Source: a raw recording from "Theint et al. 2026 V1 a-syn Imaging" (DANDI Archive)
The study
The authors inject primary visual cortex (V1) of Thy1-jRGECO1a mice with alpha-synuclein pre-formed fibrils, which seed aggregates, or a control solution, and image the awake mice through a cranial window over the following months. They ask how cortical alpha-synuclein pathology affects spontaneous and visually evoked activity.

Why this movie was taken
It is one of many sessions, with or without visual stimuli. Mouse 328, awake and head-fixed, is viewing gratings 6 months after injection; the file does not say which injection. Two-photon imaging, upper layers of V1. jRGECO1a brightens in neurons and their processes when they fire; it does not report aggregates. Left: fluorescence. Right: same field, dF/F above each pixel's 30th percentile in this clip, black 0% to white +76%; faint flickering grain is photon noise. By protocol, gratings in one of 8 directions appear for 1 s with 3 s of gray between; onset times and directions are not in the file. This is an excerpt (raw frames 224-823 of 1500, 10 Hz), 4 averaged per frame (0.4 s), 0 to 59.6 s, 1.1 µm pixels, smoothed and rigidly aligned; motion in depth and bleaching are uncorrected. The picture may be rotated or mirrored.

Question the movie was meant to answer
Which neurons and processes in this field change in fluorescence during grating viewing, when, and by how much?

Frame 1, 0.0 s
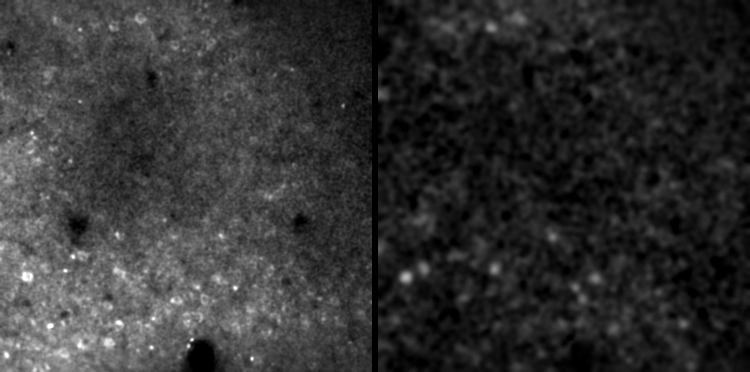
This is upper-layer mouse V1, where excitatory pyramidal neurons, the main cells in which the Thy1 promoter drives jRGECO1a, lie in a dense mesh of dendrites and axons. Several cell bodies appear as rings because the sensor fills the cytoplasm and is largely excluded from the nucleus, and the haze between them is mostly neuropil. The dark, sharply bounded gaps are probably blood vessels, which lack sensor. Small, steadily bright puncta could be processes or sensor accumulated in lysosomes, as known for jRGECO1a (PMC4846379, PMC6181368), so brightness alone does not mean firing.

When a neuron spikes, calcium enters through voltage-gated channels and binds the sensor. Fluorescence rises quickly and, in V1 neurons of Thy1-jRGECO1a mice, falls with a half-time of only about 0.11 to 0.18 s after a grating response (PMC6181368), so a response can largely vanish from one 0.4 s frame to the next. In V1, many neurons prefer particular grating directions, so successive stimuli should recruit different subsets. The study asks whether seeded alpha-synuclein pathology alters this activity, but this mouse's injection is not given.

At the start, activity is sparse. A few soma-sized sites stand above baseline, the strongest at a bright cell body in the more densely labelled, cell-rich part of the field, with weaker neighbours, while most neuropil stays near baseline. These cells have probably fired recently, but whether a grating or spontaneous activity drove them cannot be told.

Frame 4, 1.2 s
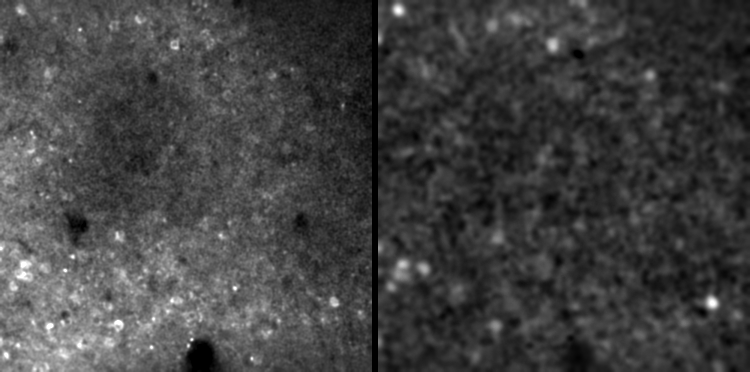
The local network becomes more active, with cells firing in a staggered sequence rather than together. By 0.4 s the neuropil has risen modestly across most of the field and stays raised. This suggests that many dendrites and axons share input, as a grating or a change in arousal could produce; the small steady puncta keep their contrast, so a shift in focus is unlikely to have lifted the haze.

Individual neurons add much larger, local transients. A cell body near one edge of the field and another in the sparser region brighten by 0.4 s. Two cells in the middle of the field peak at 0.8 s and have largely faded by 1.2 s. Another, in the cell-rich part, rises by 0.8 s and is still bright at 1.2 s, when a corner cell joins in. The small cluster active at the start stays elevated, probably through repeated spiking. Neighbours stay near baseline, so recruitment is selective. Faint streaks may be active dendrites or axons. Without onset times, direction tuning cannot be inferred.

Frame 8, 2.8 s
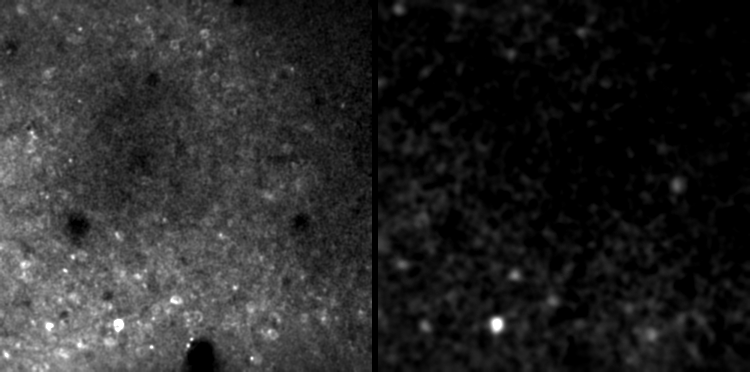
The shared activity subsides while single neurons keep firing on their own schedules. The neuropil stays raised until about 2.0 s, dims at 2.4 s and is near baseline by 2.8 s, most completely in the sparser region. A rise lasting about 2 s would fit a brief grating response plus calcium and sensor decay, but waning arousal could look similar; the steady puncta dim slightly at 2.4 s and recover by 2.8 s, so a small movement may blur that one frame without explaining the fall.

The cell-rich corner cluster narrows to one dominant neuron, which peaks around 2.0 s and fades by 2.8 s. A neuron in the sparser region rises at 1.6 s, peaks at 2.0 s and is largely gone by 2.8 s, while the cell that was brightest at 1.2 s decays first.

The clearest new event is a cell-rich-zone neuron to one side of the large vessel: only weakly raised before, it jumps at 2.4 s and stays near the top of the scale at 2.8 s. Firing hard as its surroundings quiet, it probably produced a burst of spikes that the local neuropil did not share; an off-response or spontaneous firing are both possible.

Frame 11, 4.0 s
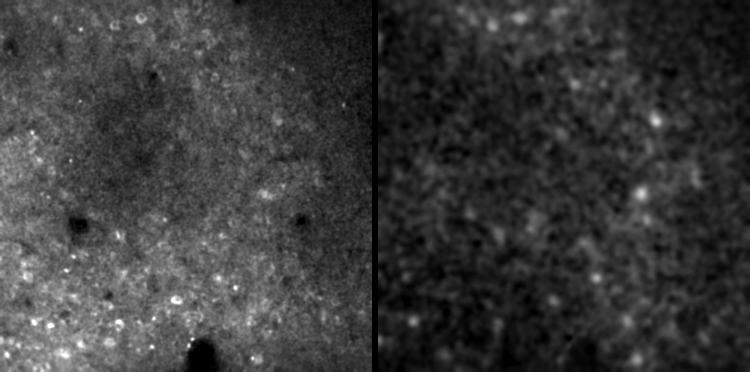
The network goes quiet, then a fresh shared wave of activity recruits some new neurons and some that have already fired. At 3.2 and 3.6 s the neuropil sits near baseline across the field, with only a few weak, brief cell signals. By 4.0 s it has risen almost everywhere within one frame, suggesting that many dendrites and axons received input together. This comes about 3.6 s after the previous rise, roughly the 4 s grating cycle, so a new grating is plausible, though arousal could also contribute.

On top of this, two neurons in the sparser region stand out, both near baseline until 3.6 s. A cluster of ring-shaped cells at the edge opposite the large vessel also brightens. Its two main cells are the ones that were already raised between 0 and 0.8 s, one of them then the brightest cell in the field at 0.4 s, so they rejoin one cycle later rather than forming a different subset. That would suit neurons driven by more than one grating direction, but two sightings are few.

The cell that dominated at 2.8 s falls to about a quarter of its signal by 3.2 s, as calcium clearance allows with this fast sensor once spiking stops.

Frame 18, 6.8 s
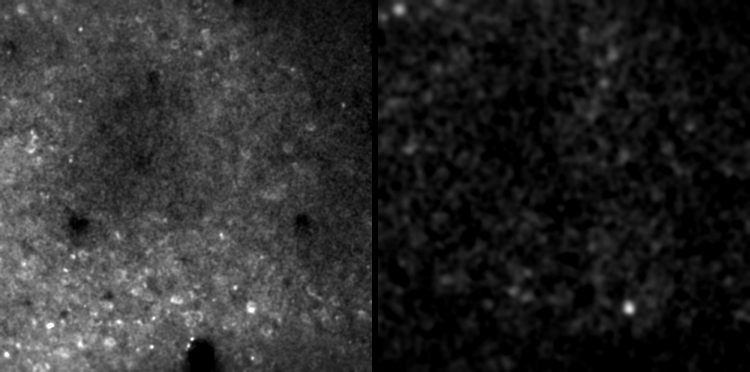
The network stays in patchy, asynchronous firing on top of shared input that lasts about 2.4 s. The neuropil that rose at 4.0 s fluctuates but remains raised through 6.4 s, with high points at 5.2 and 6.0 s, and collapses by 6.8 s. The earlier episode, from 0.4 to 2.4 s, had a similar length and ended about 4 s earlier, so repeated grating drive becomes more plausible, with arousal still possible. The small steady puncta keep their brightness through the fall, so this is a real loss of neuropil signal rather than a change of focus.

Single neurons give firmer evidence of firing. Two neighbours in the sparser region are active at 5.6 s, strong through 6.0 and 6.4 s, then fade, as calcium transients from shared or similarly timed input would. The sparser-region neuron that peaked at 2.0 s is raised again at 5.6 and 6.0 s. A neuron in the middle of the field reaches the top of the scale at 5.2 s. A corner cell stays bright from 6.0 s even after the neuropil falls. Others flash briefly, including two cell-rich-zone neurons at 4.8 s, one of them the cell that dominated at 2.8 s. At 6.8 s a different ring-shaped cell, on the other side of the large vessel, dominates, probably firing while its surroundings are quiet.

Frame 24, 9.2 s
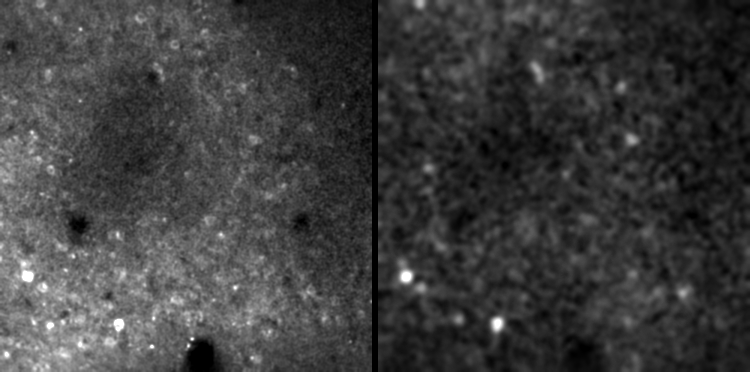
The network falls into its quietest stretch so far, then is recruited again. The ring-shaped cell that dominated at 6.8 s is near baseline at 7.2 s, a fall that calcium clearance allows with this fast sensor, so firing remains the likely reading. From 7.2 to 8.4 s little neuropil or somatic signal stands out, while the steady puncta stay as bright as before; this suggests truly low shared input rather than a depth offset.

Neuropil rises at 8.8 s and further at 9.2 s, while two cell-rich-zone neurons climb from weak signals to near the top of the scale. Their staged, much larger increases fit calcium building up during repeated spiking. One of them is the cell that dominated at 2.8 s. Dimmer neighbours and scattered neurons in the sparser region join by 9.2 s. An elongated signal beside a small, probable vessel may be an active process or soma. This rise comes about 8.4 s after the first, compatible with two grating cycles, but stimulus drive remains unproven.

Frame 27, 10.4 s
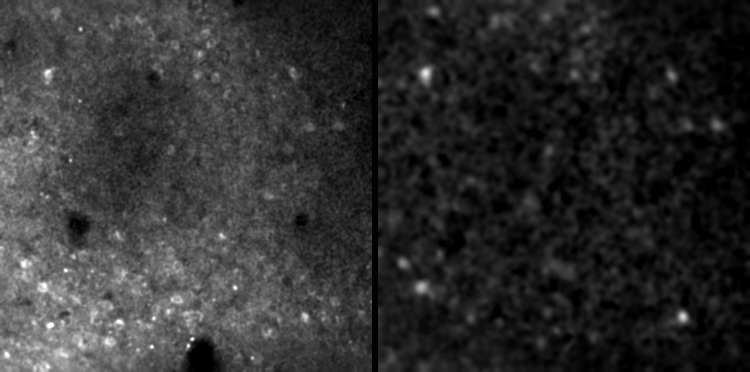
Shared activity wanes, and firing passes to a few different neurons. By 9.6 s the neuropil has dimmed by about a third, and it falls further by 10.4 s. The two cell-rich-zone neurons drop together from near the top of the scale to weak signals. One 0.4 s frame spans more than two published sensor half-decay times, so calcium clearance after a burst is enough to explain this, and the steady puncta show no sign of a focus change. The elongated signal beside the small vessel vanishes too.

New recruitment follows without a clear field-wide rise. A cell body in the sparser region, far from the large vessel, jumps at 10.0 s and is dimmer but still bright at 10.4 s, a rise and partial decay consistent with a calcium transient. It is the same neuron that peaked at 2.0 s and was raised again at 5.6 to 6.0 s. Three responses about 4 s apart match the grating cycle and make visual drive of this cell likely, although onset times are lacking. Another neuron, to one side of the large vessel, climbs from 9.6 to 10.4 s while the surrounding neuropil darkens, making selective firing likely. A few weaker cells join by 10.4 s.

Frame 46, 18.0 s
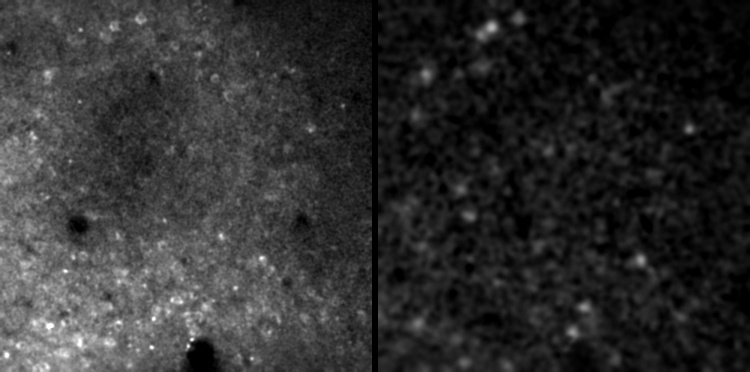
Small groups of neurons keep taking turns firing, and some come back at the spacing of the gratings, while no strong field-wide rise appears. The sparser-region neuron bright at 10.0 s returns, more weakly, at 14.0 and 18.0 s, continuing a series that began at 2.0 s. Another in the sparser region, active around 6.0 to 6.4 s, is raised again at 14.4 and 18.0 s. Such regular returns are hard to ascribe to chance and favour grating drive.

At the edge opposite the large vessel, where ring-shaped cells brightened at 4.0 s, two neighbours are active at 12.0 and 12.8 s, mostly near baseline at 14.4 to 16.0 s, and raised together again at 18.0 s. Repeated joint activity suggests shared input or similar tuning.

Other cells fire on their own. Two of the cell-rich-zone neurons bright at 10.4 s flicker irregularly until 11.6 s, with separate rises that suggest fresh spiking rather than slow clearance. One cell-rich neuron reaches the top of the scale at 15.2 s and another at 16.0 s. A cell beside the large vessel, weak at 11.6 s, is among the brightest at 16.8 s.

At 12.8 s the neuropil is raised opposite the large vessel but lower around it, so neuropil input may differ between parts of the field.

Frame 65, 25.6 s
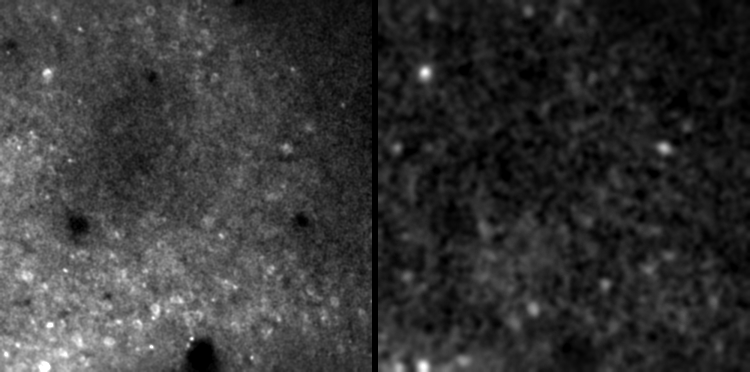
The network runs through a quick relay of strongly firing neurons broken by brief lulls, each moment with a different cast. At 19.2 s little stands out except one neuron. Four cell-rich-zone neurons then reach or approach the top of the scale in turn, at 19.6, 20.0, 20.4 and 21.2 s. The field drops to its lowest at 20.8 s and is low again from 22.8 to 23.6 s. Between these lulls, at 22.0 s, one mid-field neuron becomes very bright while its neighbours stay dim. At 23.6 s a cell at the field's edge fires while almost everything else is silent, and at 24.0 to 24.4 s a group led by one very bright cell-rich-zone neuron appears, with others scattered across the field.

Single-cell histories bear on the cause. The bright 24.4 s neuron also led at 16.0 and 19.6 s and is faint by 25.6 s, compatible with calcium clearing after spiking. The sparser-region neuron active at 10.0, 14.0 and 18.0 s is raised again at 22.0 s and returns much brighter at 25.6 s, while its then-active neighbours stay near baseline. Its steady spacing of about 4 s favours grating-driven firing over spontaneous activity or movement, although several of the other neurons keep no such time.

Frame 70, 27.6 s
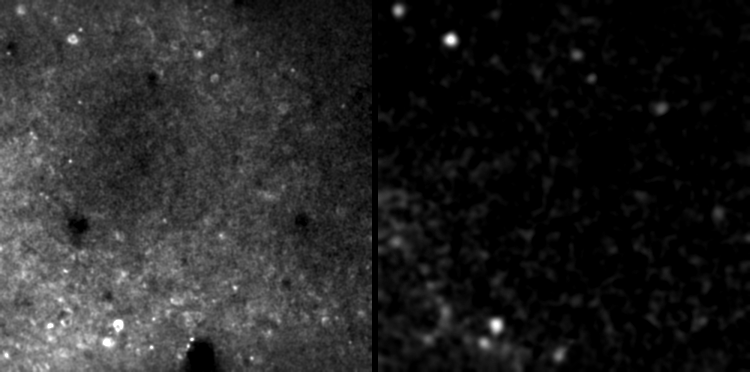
Firing spreads through the cell-rich zone in the broadest recruitment so far, then drains away. The two sparser-region neurons bright at 25.6 s fade within about 0.8 to 1.2 s, as expected from calcium clearance with some further spiking. Neuropil rises in the cell-rich zone, peaks there at 26.4 s at roughly 23% above baseline, stays raised through 27.2 s and is near baseline almost everywhere by 27.6 s. About 30 soma-sized sites are raised at 26.4 s.

Individual neurons follow separate time courses. A cell abutting the large vessel jumps at 26.4 s, stays bright at 26.8 s and then fades stepwise, a convincing calcium transient. Another neuron, weak at 26.4 s, peaks at 26.8 s and decays by 27.6 s. Cell-rich-zone neighbours take turns, and one stays bright from 26.8 to 27.6 s. Two cells near the far edge become bright at 27.2 s; one is still strong as its surroundings go dark, so selective, probably repeated spiking explains it.

The first part fits the 4 s series, since the sparser-region neuron of 18.0 and 22.0 s is bright at 25.6 and 26.0 s. The prolonged cell-rich firing afterwards outlasts a brief grating response; off-responses, arousal or spontaneous firing could contribute.

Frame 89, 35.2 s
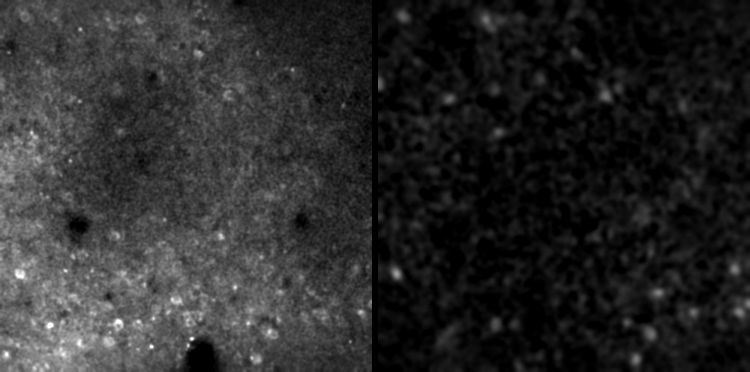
Activity collapses almost to nothing, then two short episodes recruit an overlapping set of neurons. By 28.8 s the cells bright at 27.6 s have faded and nearly the whole field sits below baseline. The small steady puncta keep their full contrast, so the fall reflects reduced neuropil signal rather than a loss of focus; the baseline itself includes some ongoing activity, so true quiet can lie below it.

At 30.0 s neuropil rises moderately, mostly in the cell-rich zone, and scattered neurons light up, including one on each side of the large vessel and one in the sparser region. One vessel-side cell peaks at 30.4 s. All three fade by 31.2 s; one vessel-side cell is weakly raised again at 32.8 s, and all are bright at 34.0 s, joined by a third cell beside the vessel. Between these episodes other cells fire, including a cell-rich-zone neuron at 32.0 to 32.4 s.

Recurrence of the same cells 4 s apart supports time-locked drive. The sparser-region neuron makes the case strongest, since it was also raised at 18.0, 22.0 and 25.6 to 26.0 s.

By 35.2 s the newly recruited vessel-side cell is only faint, as calcium clearance would produce, and firing passes to dimmer, scattered neurons.

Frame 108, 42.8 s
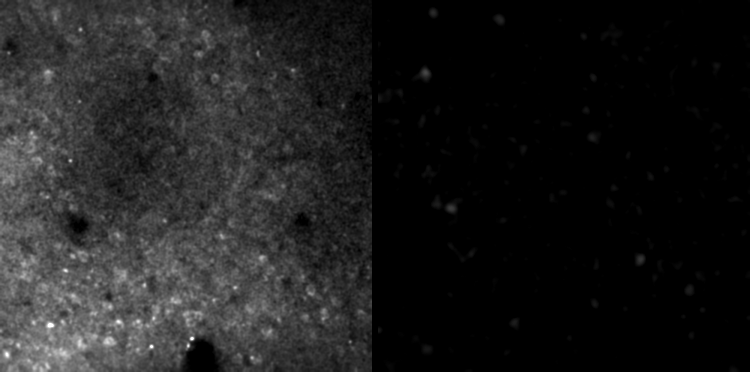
Firing passes from two strongly active neurons to a broader, shared episode, with selected cells still answering as the field quiets. At 36.4 s two ring-shaped neurons in the sparser region reach near the top of the scale while their neuropil stays dark. One was weakly raised at 35.2 s, so selective spiking is likely; a faint signal touching the other may be a dendrite or a neighbour. Both are near baseline by 37.6 s.

At 37.6 s neuropil is raised only in the cell-rich corner. At 39.2 s the pattern reverses: that corner is dark while most of the field brightens. Steady puncta on both sides keep their contrast, so different regional input is a better explanation than a tilt of the tissue. Four neurons near or toward the edge opposite the large vessel far exceed the haze, so they probably fired together. By 40.4 s they have faded, and at 40.8 s two cell-rich-side neurons fire strongly.

At 42.0 and 42.4 s the sparser-region neuron of 30.0 and 34.0 s is again one of the brightest cells against a near-silent field. It was barely raised around 38 s, so it seems to have missed one turn and kept time on the next, which supports grating drive. By 42.8 s nearly everything falls below baseline.

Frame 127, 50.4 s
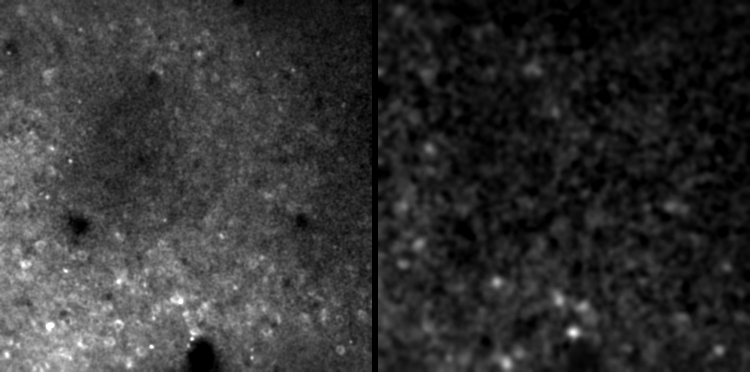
Lulls alternate with recruitments, and one cell-rich-zone neuron near the field's edge fires repeatedly. The field is very quiet at 43.2 s, and at 44.0 s only two sparser-region neurons stand out. At 44.8 and 45.2 s the edge neuron reaches the top of the scale, bright enough to dominate raw fluorescence, while neuropil rises only slightly across the field. An increase this local is most likely a spike burst. It fades at 45.6 s and is near baseline by 46.0 s, a normal pace for calcium clearance.

Activity continues elsewhere: a mid-field neuron, last very bright at 22.0 s, returns at 46.0 s, and two others are strong at 47.2 s, when the edge neuron fires again. Silence returns at 48.0 s, with the steady puncta little changed. The edge site is raised once more at 48.4 and 49.2 s, elongated at 49.2 s as if that cell and a touching neighbour were both active. Its returns are irregular, so it does not follow the 4 s cycle.

The sparser-region neuron bright at 42.0 s does keep that cycle, rising at 46.0 s and more strongly at 50.0 s. By 50.4 s activity has passed to a group to one side of the large vessel, with cell-rich neuropil raised too.

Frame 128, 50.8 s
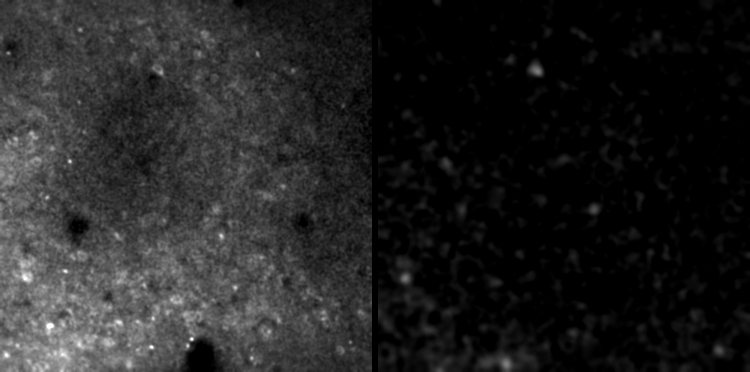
The shared recruitment ends abruptly: within 0.4 s the group beside the large vessel loses most of its signal and neuropil falls to or below baseline nearly everywhere. With a published half-decay of about 0.11 to 0.18 s in such mice (PMC6181368), calcium clearance can remove this much signal in one frame once spiking stops. Most small, steadily bright puncta remain visible in raw fluorescence and the somatic rings stay in place. The puncta are slightly dimmer around 50 to 51 s, so a small movement may add to the change, but it cannot account for the whole fall.

Two neurons stay raised but dimmer, one in the cell-rich zone beside the large vessel's sector of the field and one toward a corner, compatible with calcium clearing after recent spiking. Another cell-rich-zone spot brightens close to one that fades, so it may be a different cell. Beside a small, probable vessel, a weak signal strengthens as a ring-shaped structure appears there in raw fluorescence, probably a soma that has begun to fire.

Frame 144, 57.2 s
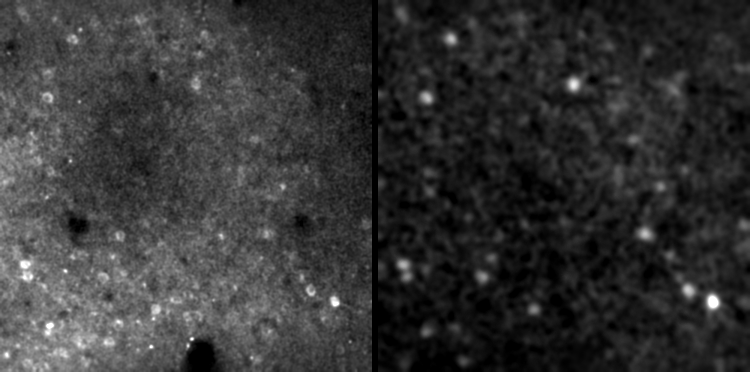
The network moves from scattered single-cell firing to a broad shared recruitment. At 52.0 s one cell-rich-zone neuron stands out most; by 52.8 s it has faded and two neighbours in the cell-rich zone are active. At 53.6 s a sparser-region neuron fires strongly. At 54.0 s a cell-rich-zone neuron toward the field's edge reaches the top of the scale while most neuropil stays dark, so a spike burst is likely. Two others at 54.0 s are familiar: the sparser-region neuron raised at 46.0 and 50.0 s, and the mid-field neuron bright at 22.0 and 46.0 s. Their return at multiples of 4 s supports grating drive.

From 54.8 to 55.6 s all of this disappears and the field falls about 17% below baseline. The steady puncta lose at most a few percent, so the neuropil has mostly gone quiet rather than out of focus.

By 57.2 s neuropil is raised across the field and about a dozen neurons exceed it. The brightest, the same cell that dominated at 0.8 to 1.2 s, has a thin process visible in raw fluorescence, probably a dendrite or axon filled with calcium-bound sensor. The 54.0 s neuron is dimmer, beside an active touching neighbour, and one cell from 52.8 s returns. Shared drive, from a grating or arousal, is plausible.

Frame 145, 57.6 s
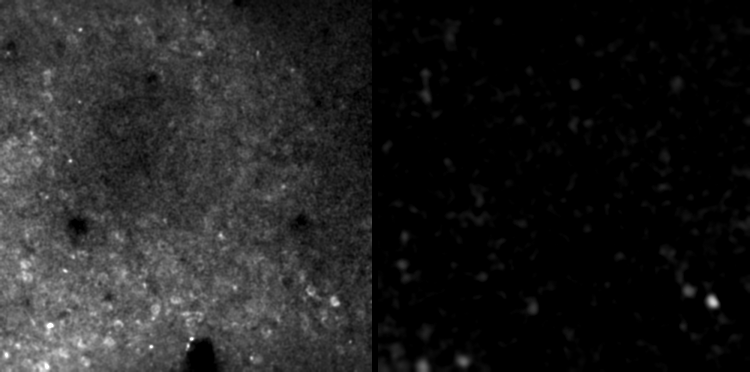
The broad recruitment ends within one 0.4 s frame as spiking stops and calcium is cleared; the field loses about a tenth of its fluorescence. Neuropil falls below baseline almost everywhere, and most of the dozen neurons raised at 57.2 s drop to faint traces or disappear, including the touching pair at the cell-rich edge. The tissue shows little sign of moving: steady puncta and the large vessel's outline are unchanged, and faint rings remain where the somata were bright. With such fast sensor decay, a true end of the response is the better reading.

The brightest neuron remains far above its surroundings while its nearby partner dims, so continuing spiking is likely. Both keep their place and now show clear rings around dark nuclei, although the thin process is no longer clear. Two cell-rich-zone sites to one side of the large vessel brighten against the general loss. Both also brightened at 25.6 s, eight grating cycles earlier, so they are probably neurons that have newly fired.

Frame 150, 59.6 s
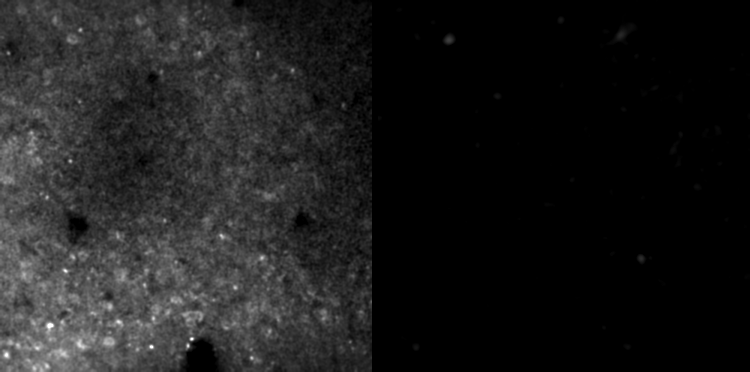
Individual neurons finish their responses, and the clip ends in another near-silent field. The neuron that dominated at 57.6 s dims sharply by 58.0 s, is faint at 58.4 s and is gone by 58.8 s, a course that calcium clearance after a tapering spike train could produce. Of the two cell-rich-zone sites I noted at 57.6 s, one brightens further at 58.0 s, which supports firing; the other drops out at once, as a brief response would with this fast sensor.

Activity then passes to the sparser region: one neuron lights up only at 58.4 s, another is raised at 58.0 and 58.8 s. At 59.2 s three neurons near the edge opposite the large vessel stand well above the haze, so a small group probably fired close together.

By 59.6 s one of them is gone, one is dim, and the third is dim and elongated, while nearly the whole field falls about 10% below baseline. The steady puncta keep their contrast, so low neuropil activity is a likelier cause than movement in depth; bleaching or a slow fall in arousal may have lowered the field over the minute. Without onset times, neither the group nor the lull can be tied to a particular grating.

